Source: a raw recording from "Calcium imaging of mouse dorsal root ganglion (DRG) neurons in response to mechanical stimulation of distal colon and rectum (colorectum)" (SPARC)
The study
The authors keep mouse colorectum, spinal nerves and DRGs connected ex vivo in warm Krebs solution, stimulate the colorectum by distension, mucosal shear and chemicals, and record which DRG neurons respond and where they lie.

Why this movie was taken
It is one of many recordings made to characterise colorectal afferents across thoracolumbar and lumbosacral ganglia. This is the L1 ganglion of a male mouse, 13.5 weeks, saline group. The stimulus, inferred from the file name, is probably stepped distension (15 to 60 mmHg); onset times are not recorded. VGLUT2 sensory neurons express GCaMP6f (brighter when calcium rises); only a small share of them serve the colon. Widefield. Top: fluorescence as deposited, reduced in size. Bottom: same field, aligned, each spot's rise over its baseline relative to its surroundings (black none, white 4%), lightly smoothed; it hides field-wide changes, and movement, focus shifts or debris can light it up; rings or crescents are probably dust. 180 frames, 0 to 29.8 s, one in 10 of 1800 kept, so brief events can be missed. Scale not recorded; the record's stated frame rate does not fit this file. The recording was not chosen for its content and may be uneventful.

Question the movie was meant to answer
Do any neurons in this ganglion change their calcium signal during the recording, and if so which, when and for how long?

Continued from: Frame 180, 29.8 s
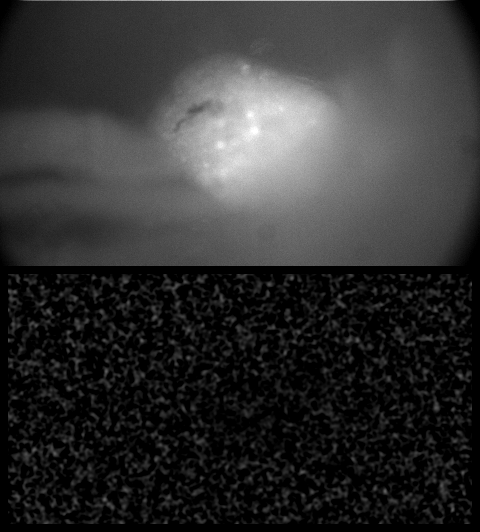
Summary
DRG sensory neurons carry signals from peripheral endings to the spinal cord. Spikes that invade the soma open voltage-gated calcium channels, and GCaMP6f reports the calcium load until pumps and buffers remove it. In this L1 ganglion, one neuron beside the dark streak (possibly a surface vessel) did this convincingly. It showed brief calcium episodes beginning at about 0.3 and 1.3 s, then three longer bouts: about 2.8–6.7 s, 7.2–9.5 s and 10.2–12.3 s. After a pause it gave two more isolated episodes, at 17.2 and 24.5 s. Each onset took no more than one or two sampling intervals and decayed with a time constant of roughly 0.4–0.7 s. Isolated episodes raised the soma by about 5–8% over its surroundings, and reloads during bouts summed to about 9–13%. Single spikes or short bursts probably produced the isolated episodes, and repeated spikes the bouts. The other somata gave no sharp transient. Arcs along the streak and marks shared across structures from 21.3 to 26.1 s match a held displacement of the ganglion, not firing.

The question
The movie answers it partly. Yes, one neuron changed its calcium signal: two brief episodes, three bouts of roughly 4, 2.3 and 2.1 s, and two isolated episodes of about a second each. It is only faint at 6.7 s, between bouts, is a compact bright soma at 11.5 s, and is absent at 0.0, 21.1 and 29.8 s. None of its onsets coincides with a shift of the tissue. Timing is known only to the sampling interval. A weak mark deeper in the ganglion, from about 10 to 13 s and peaking near 2% at 12.0 s, leaves a second neuron possible but unproven. Without stimulus times, the movie cannot say whether the active cell is a colonic afferent or whether distension drove it.

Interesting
1. The active neuron fired in dense bouts for about 11 s, then only twice in the remaining 18 s. I am confident of the pattern, not its cause. A stretch response that adapted or ended would fit, but so would spontaneous firing. In another recording of this ganglion, labelled as mucosal shear, a soma at the same place also fired in irregular bouts. Muscular-mucosal afferents, which answer both stimuli, are described for the mouse pelvic but not the splanchnic pathway (PMC6288476), so ongoing activity independent of the stimulus is a reasonable guess. Repeating distension with logged pressure, adding unstimulated controls, and recording spikes from the soma or its axon would separate these.

2. The responding soma was inconspicuous at rest, while the brightest somata gave no clear response. Low resting calcium or weaker expression would make its transients easier to see, but depth or focus could also explain this. I am moderately sure of the observation, from one cell. Comparing resting fluorescence with evoked responses across many cells, using confocal imaging and a calcium-independent marker, would test it.

3. The deeper mark rose and faded gradually during and after the third bout, outlasting the active neuron. It stayed in one place, and the ganglion kept still until about 13.0 s, so whole-tissue movement does not explain its rise. It might be a second, out-of-focus neuron with slower calcium handling, or a local focus change. My confidence is low. All 1800 frames, together with re-recordings using a static reference dye at several focal depths, could decide it.

